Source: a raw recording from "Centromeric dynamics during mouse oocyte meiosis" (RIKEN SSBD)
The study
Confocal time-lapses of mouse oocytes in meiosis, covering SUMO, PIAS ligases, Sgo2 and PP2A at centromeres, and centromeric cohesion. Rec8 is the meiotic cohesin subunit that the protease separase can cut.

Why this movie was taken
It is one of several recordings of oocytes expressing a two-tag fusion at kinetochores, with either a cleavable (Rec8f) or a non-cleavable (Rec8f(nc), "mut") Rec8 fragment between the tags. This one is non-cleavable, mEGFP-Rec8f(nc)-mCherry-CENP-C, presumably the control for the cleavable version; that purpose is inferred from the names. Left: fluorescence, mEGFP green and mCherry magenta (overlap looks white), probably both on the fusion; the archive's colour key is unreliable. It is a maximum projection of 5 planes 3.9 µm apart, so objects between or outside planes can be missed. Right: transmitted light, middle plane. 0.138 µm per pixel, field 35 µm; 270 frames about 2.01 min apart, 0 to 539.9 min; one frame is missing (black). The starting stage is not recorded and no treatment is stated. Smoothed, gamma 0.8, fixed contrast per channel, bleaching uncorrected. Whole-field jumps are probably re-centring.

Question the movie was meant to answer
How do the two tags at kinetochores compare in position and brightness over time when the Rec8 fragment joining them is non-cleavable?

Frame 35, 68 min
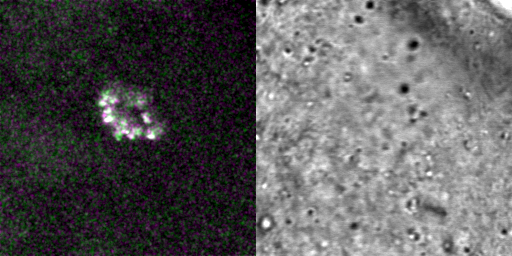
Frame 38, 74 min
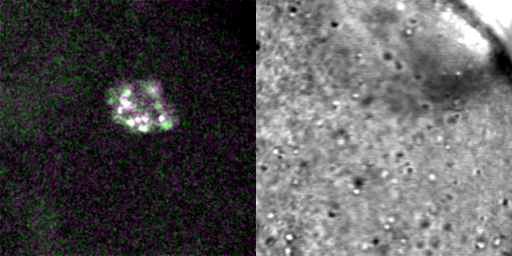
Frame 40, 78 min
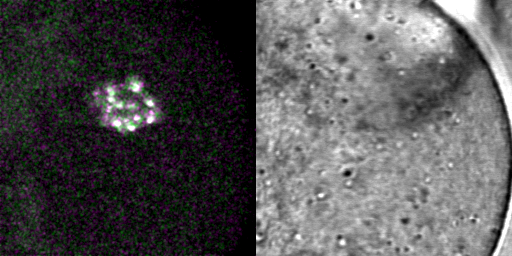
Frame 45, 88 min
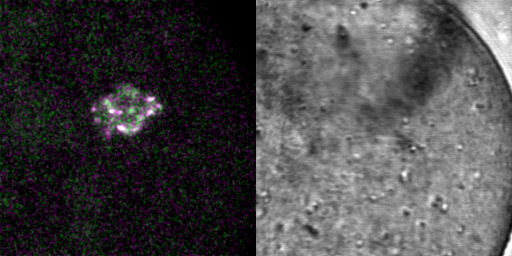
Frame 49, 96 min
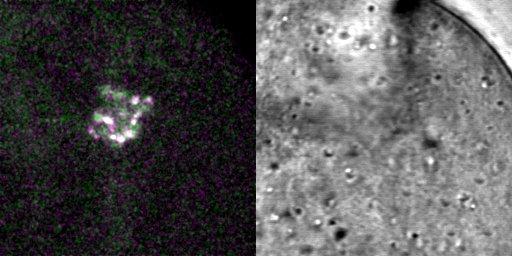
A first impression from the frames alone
The CENP-C fusion appears to surge on centromeres after anaphase I, then drop to a stable low level before the meiosis II spindle appears. Seen: the compact set becomes very bright in both tags (sheets at 68–106 min). It is clearly weaker by 116–118 min and faint by 124–128 min, then holds roughly that level to 540 min. The notes' display-scaled sums put one set above the whole undivided group at about 72–102 min, then at about a quarter to a third of that value. A step followed by hours of stability does not fit steady bleaching, and the unchanged tag ratio excludes linker cutting. The drop precedes or accompanies the return of a granule-poor zone at about 138–153 min. Established: centromere assembly in mitotic cells depends on cell-cycle state and CDK activity, and CDK1 phosphorylation can promote CENP-C binding to CENP-A, so a rise at low CDK would not be the simplest prediction. Inference: a brief loading window between the divisions, perhaps through other CENP-C partners, followed by eviction or exchange. Compaction of the set into fewer planes, then spreading between planes 3.9 µm apart, could produce much of the same curve.

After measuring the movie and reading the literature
Egg centromere tag dims between the divisions
In four of four mouse egg recordings that include the first division, a fluorescent CENP-C fusion looks bright in the bunched centromeres and then dims about 65 to 75 minutes after separation; whether extra protein was first loaded is not shown.

The tests that would decide this could not be run: unclipped full-volume signal, a CENP-A reference, endogenous CENP-C, and any measure of CDK1 or exchange. One test that could be run, the brightness of isolated spots, went against the proposed loading. Medians do not rise from metaphase I to the bright phase in 0 of 3 movies with a baseline showing a gain, although clipping limits that test.

What is seen is a fall. In 4 of 4 dividing oocytes recorded (main plus three others; two further movies show no division), the compact centromere set dims with a half-drop 64, 64, 72 and 74 min after separation. In main the summed signal goes from 223k to 81k in about 20 min, without growth in area, and then stays at 56-68k for hours. Steady bleaching does not give that shape. The tag ratio shows no lasting shift in the non-cleavable movies. Transmitted light dims for some of these frames in main but recovers while the signal stays low; it is steady in other4. Isolated spots fall clearly in 3 of 4.

Before that, one set sums to 2.2-2.9 times half the undivided group in 3 of 3 movies with a baseline. The 2.9 is about 2.3-2.5 if other3's earlier, higher baseline is used. other4 starts in anaphase and has no baseline.

Could maximum projection of planes 3.9 µm apart make this? For the bright phase, possibly in large part. Simulated compaction in random orientation gives only about half the metaphase sum, but a plate lying in a focal plane with tight blur gives 1.44 times, more than main's 1.3. The simulated sets were smaller and showed fewer spots than the real ones, so they cannot settle it. For the drop, flat-to-round change gives at most 2.6-fold; main and other3 (2.8) only just exceed that, other4 (5) clearly does, other7 (1.8) does not.

I therefore commit to a real, timed loss at about 60%, and a true gain beforehand at about 35%. The level afterwards is mostly what halved chromosome number would give (0.62 in main, 0.8-1.04 in other3). In main the drop precedes the granule-poor zone at about 138-153 min; this order was not measured in the others.

Cause is untested. CDK1-dependent exchange is an inference from DT40 cells, where CENP-C is mobile in interphase and immobile in mitosis (PMC8942963), the nearest paper opened. Fly male meiosis shows falling CENP-C as meiosis progresses. What would be new is the timed fall in mouse oocytes. The likely source, Ding 2018, was not available, so Fig. S4A may already show it.

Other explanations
1. Projection, bunching and in-set haze as main cause of the BRIGHT phase (about 50%). For: isolated-spot medians flat; a thin plate lying in a focal plane with 1.2 µm blur gives 1.44 of metaphase sum, above main's 1.3. Against: needs chance alignment for most of an hour; other3's set looks tilted while bright; excess sum in 3 of 3.
2. The same as main cause of the DROP (about 30%). For: the set changes shape as it dims; flat-to-round gives 1.3-2.6x; other7's 1.8x fits. Against: 2.8x, 2.8x and 5x elsewhere; isolated spots also fall.
3. Halved chromosome number plus sister splitting: explains most of the lower level after the drop relative to metaphase I (other3 1.04 of expectation, about 0.8 with the earlier baseline; main 0.62), not the timing of the fall in sum.
4. Diffuse fusion on compact chromatin adding to the sum: not tested.
5. Bleaching (<3%): stable for hours after the step.
6. Illumination or gain (<5%): main's transmitted light dims during the drop but recovers; it is steady in other4 (139-141) and cytoplasm does not step with the drop.
7. Linker cutting (<2% in non-cleavable movies): tag ratio has no lasting shift.
8. Behaviour of the overexpressed fusion, not endogenous CENP-C: not separable.

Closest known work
Nearest opened: PMC8942963 (passages). CENP-C is highly mobile in interphase and immobile in mitosis in chicken DT40 cells, and CDK1 phosphorylation favours CENP-A binding. Same: cell-cycle-dependent behaviour of CENP-C. Differs: FRAP in somatic cells. Left as new, if real: a timed fall of centromeric CENP-C fusion between mouse oocyte divisions.
PMC3531500 (passages): fly male meiosis, CENP-C decreases as meiosis progresses and CID falls between the end of meiosis I and the start of meiosis II. Same: loss at this transition. Differs: species, sex; no surge in the passages read.
PMC3093364 (passages): CENP-C recruited in mitosis and interphase in fly cells; cites anaphase recruitment in fly embryos (Schuh 2007, not opened). Differs: replenishment, not rise and fall.
PMC10721191 (passages): fly oocyte prophase CENP-C; cites anaphase/G1 and prophase loading.
PMC12436617 (passages) and PMC8629431 (passages): mouse oocyte meiosis, no CENP-C level data in the passages.
PMC2652116 (abstract only): male mouse, outer and inner centromere proteins absent at anaphase/telophase I and reloaded.

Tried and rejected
WITHDRAWN after rechecking. (1) other4's 54k-to-233k rise as one set: frames 1-6 show both sister sets while the field moves, so the two values may come from different sets, and frames 1-3 are in anaphase, when sums also dip in main (127k) and other3 (126k). (2) Calling other3's measured set the oocyte set: two sets are in view to frame 98 and the region probably switches; the drop is measured on the lower set only, and which cell is the polar body was not settled. (3) Spot counts as evidence against thin axial blur: the simulated sets do not match the real areas or compact counts. (4) 'No transmitted-light change'.
ALSO. First measurement run returned nothing. other4's 18x and other7's later ratio are invalid, because those sets are later lost; the half-drop times are only slightly affected. other7 frames 19-24, the spike at frame 32 and after about 67 are unreliable. other7's green/magenta recovery from 0.57 to 1.0 occurs while both tags fall, in one set, so replacement is not shown.
NOT RUN: unclipped intensities, full z, geometry-matched simulation; the tool allowance ended.

